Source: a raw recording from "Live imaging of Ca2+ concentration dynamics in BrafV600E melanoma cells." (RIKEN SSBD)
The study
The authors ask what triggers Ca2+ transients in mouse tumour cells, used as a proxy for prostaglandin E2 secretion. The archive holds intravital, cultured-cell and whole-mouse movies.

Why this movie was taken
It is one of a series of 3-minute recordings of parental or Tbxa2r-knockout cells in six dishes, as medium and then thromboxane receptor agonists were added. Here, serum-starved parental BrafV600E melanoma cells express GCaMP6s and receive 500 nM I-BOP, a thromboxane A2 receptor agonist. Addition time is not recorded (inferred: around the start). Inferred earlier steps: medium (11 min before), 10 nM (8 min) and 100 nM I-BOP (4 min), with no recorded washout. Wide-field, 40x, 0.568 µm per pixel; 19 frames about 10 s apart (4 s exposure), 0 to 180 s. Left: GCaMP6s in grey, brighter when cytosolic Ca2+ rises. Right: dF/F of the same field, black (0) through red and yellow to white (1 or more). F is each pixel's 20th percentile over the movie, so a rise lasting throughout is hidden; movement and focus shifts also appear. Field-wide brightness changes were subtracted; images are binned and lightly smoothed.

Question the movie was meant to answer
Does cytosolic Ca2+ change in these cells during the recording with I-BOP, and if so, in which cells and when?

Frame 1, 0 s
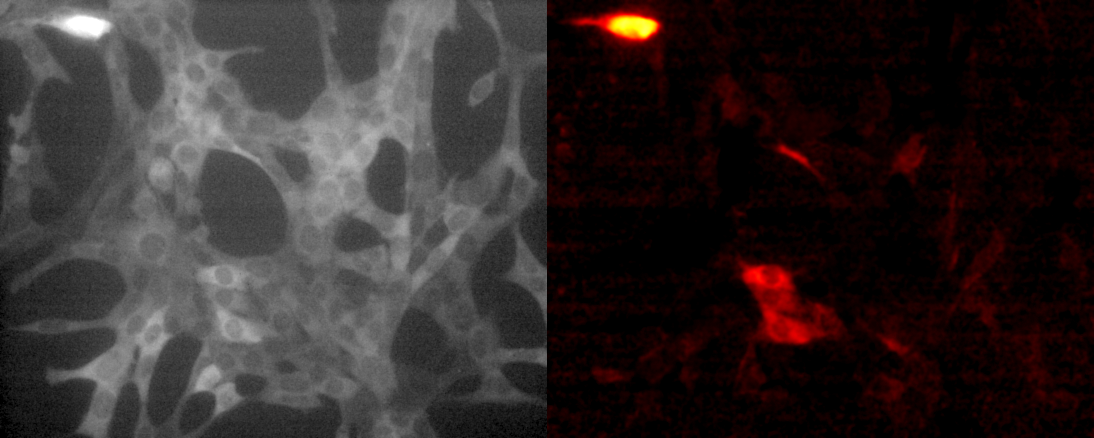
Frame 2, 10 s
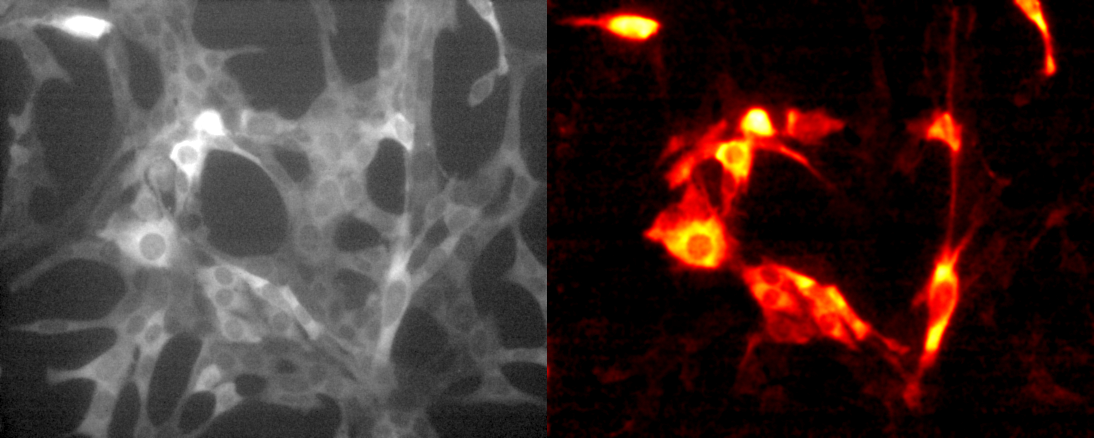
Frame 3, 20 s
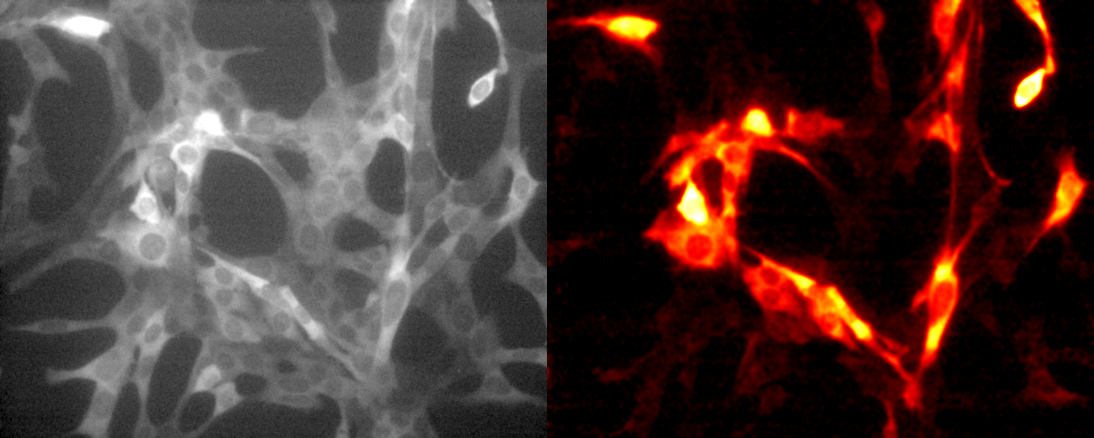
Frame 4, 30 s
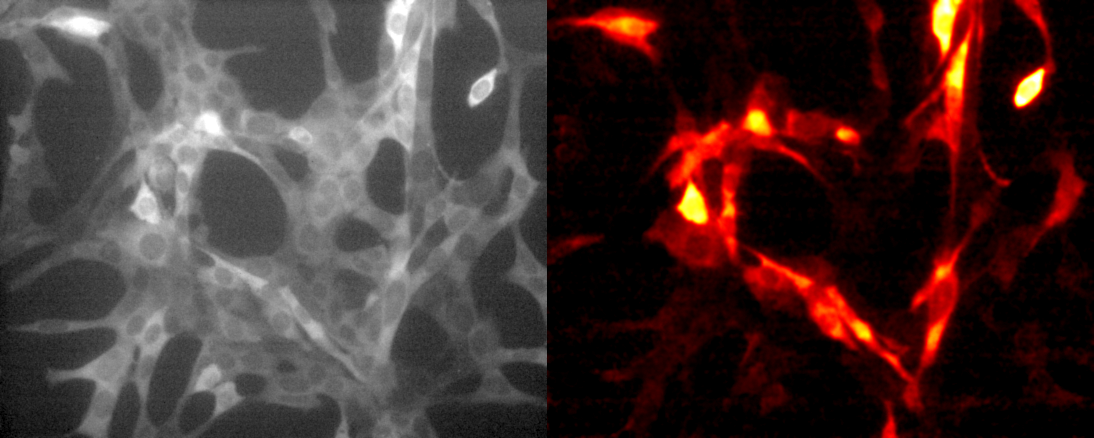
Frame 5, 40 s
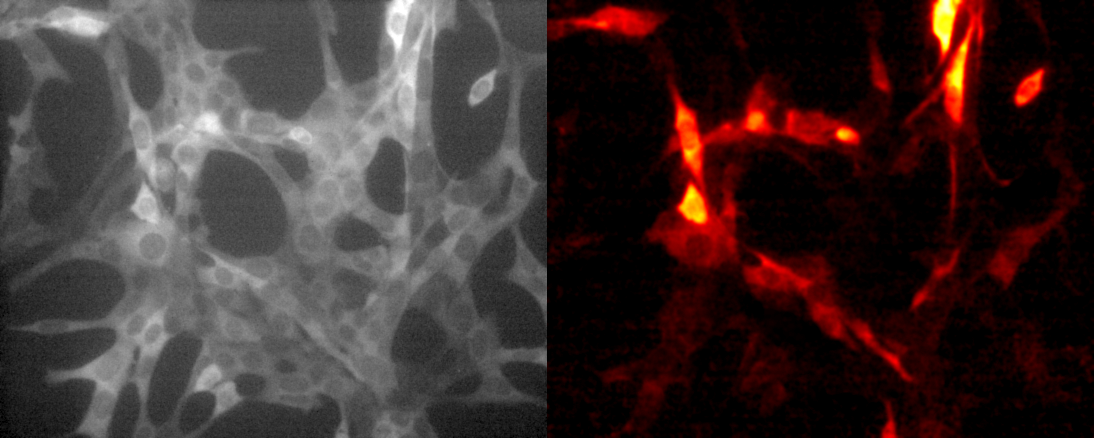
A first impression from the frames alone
The arcing rim process repeatedly outlasts or follows its ring-shaped neighbour, as if the pair were a leader and a delayed follower. Seen: the ring-shaped cell peaks near 10, 70 and 160 s. The arc is raised at 10-30 s, persists and stands out at 80-100 s after the ring cell collapses, and is raised at 180 s once the ring cell is quiet. The order in the last two rounds is similar, with the arc late by roughly 20 s. The arc is also raised at 0 s with the ring cell quiet, which would fit either an unseen earlier ring transient or independent firing. Inference: a slow relay (gap-junction IP3 or a secreted messenger such as ATP or a prostanoid), or the same agonist drive with slower release and clearance in the arc cell. The notes treat the late events separately; the recurring order is the new point. With about three rounds, chance is not excluded.

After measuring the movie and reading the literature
Neighbouring cells' calcium flashes keep no fixed order
In a melanoma dish given a thromboxane mimic, two adjoining cells each flash with calcium three times, but the supposed follower clearly starts after the supposed leader in only one of three rounds, so a relay between them is not shown.

The tests that would decide cause could not be run: there are no blocker data, sampling is every 10 s, and the 100 nM movie of this field was not available. One timing test came out against my reading and is given below.

In a dish of mouse melanoma cells given 500 nM I-BOP, a ring-shaped cell on the rim of a gap and an adjoining cell with an arcing process both flash repeatedly. The first reader saw a leader and a follower about 20 s late.

The flashes are real and belong to two cells. The ring cell peaks at 10, 70 and 160 s; the arc is up at 0-30, 60-100 and 180 s. At the ring cell's 160 s peak the arc is dark, and the field moves by no more than 0.15 px. Neither shows a transient in the medium movie.

The fixed order is not there. The arc starts clearly after the ring cell in one of three rounds. In round one it is already up at 0 s, with the ring cell at its minimum; in round two both start at 60 s; in round three the ring cell rises from 150 s and the arc at 180 s, the last frame. A ring transient before the recording could precede the 0 s rise, which is unseen. The arc does outlast the ring cell in round two (half-decay 24 s against 10 s) but not clearly in round one (15 s against 16 s).

With cell fragments merged, 12 of 39 other regions lead the arc at least as well as the ring cell over the whole movie, and 15 of 39 in the later frames. Against this, in those later frames the ring-to-arc order beats all 13 other shifts, only 1 of 39 other regions does so, and the ring cell alone rises in both later rounds. Near pairs also score high more often than far pairs in this movie (16/50 against 328/1456), though not consistently in four others. Yet 239 of 1456 far pairs also beat all shifts, so such an order is common without contact.

The best account is irregular spiking of each cell after a near-common start, with a longer second transient in the arc cell. That is inference, for one pair. A weak relay with variable delay stays possible, at about 12%. Averaging by 4 s exposure and 10 s spacing can hide or reverse true orders below about 10 s, and the excerpt cuts off the first and last arc events; binning and the dF/F baseline do not create them, since raw levels agree.

The nearest paper opened, PMC4873241, reports irregular, unsynchronised oscillations between neighbours in histamine-treated endothelial networks. What is left as new is another instance in melanoma cells. The source paper was not found.

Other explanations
1. Slow relay ring to arc (gap-junction IP3, ATP or prostanoid), about 12%. For: cells adjoin; the three results listed as against above. Against: arc up before the ring at 0 s, common onset at 60 s, delay from 0 to 30 s. Mechanism untested.
2. Same drive with slower release and clearance in the arc cell, as the whole account, about 10%. For: round-2 half-decay 24 s against 10 s. Against: equal in round 1; each cell has a moment alone (ring 160 s, arc 180 s).
3. Arc leads ring, about 2%. For: 0->10 s. Against: one round only.
4. Bleed-through, <1%: arc dark at the ring's 160 s peak.
5. Drift, focus or processing, <1%: shift <=0.15 px; between 170 and 180 s only the arc cell and one site across the gap rise by >0.12; raw levels agree.

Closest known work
Nearest: PMC4873241 (opened in passages). Histamine-treated endothelial cells in capillary-like networks oscillate irregularly with no apparent synchrony between neighbours. Same: agonist, network-shaped culture, unsynchronised neighbours. Differs: endothelium, histamine, gap junctions blocked there. Left as new here: only one further instance, in melanoma cells with I-BOP.
PMC2917103 (opened in passages): Ca2+ spikes as random sequences with intervals of tens of seconds; modelling with astrocyte data.
PMC8601605 (opened in passages): gap-junction 'initiator' and 'standby' cells in fly wing discs, the known form of the relay idea; different tissue.
PMC10945702 (opened in passages): a Ca2+ transient in one MDCK cell leads to PGE2-driven PKA activation in neighbours; a PKA response, not a Ca2+ follower, in the passages read.
PMC5226819 (not opened, listed): model of gap-junction coupling between cells of unequal agonist sensitivity.

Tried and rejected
- Bleed-through, drift, saturation; the per-pixel baseline as cause of the order (raw levels).
- Touching against apart event lags: touching pairs tighter (SD 1.52 against 2.28 frames), which goes against independence, but many ROIs were fragments of one cell; replaced by merged ROIs.
- Unmerged ranks (29 of 83 and 27 of 83; near pairs 40% in this movie) superseded by a check. Merged ROIs are automatic, and the ring ROI may include a neighbouring process.
- Cross-correlation ring-arc is flat at 0 to +20 s (0.40, 0.41, 0.43): no defined lag.
- Whole-movie circular shifts: 11% match or beat ring->arc.
- A cell across the gap, about 70 um away, matches the arc at zero lag better than the ring does (hand masks 0.75 against 0.40) and rises with it at 180 s. Found after the fact; it also stays up at 110-120 s when the arc is down, so no link is claimed.

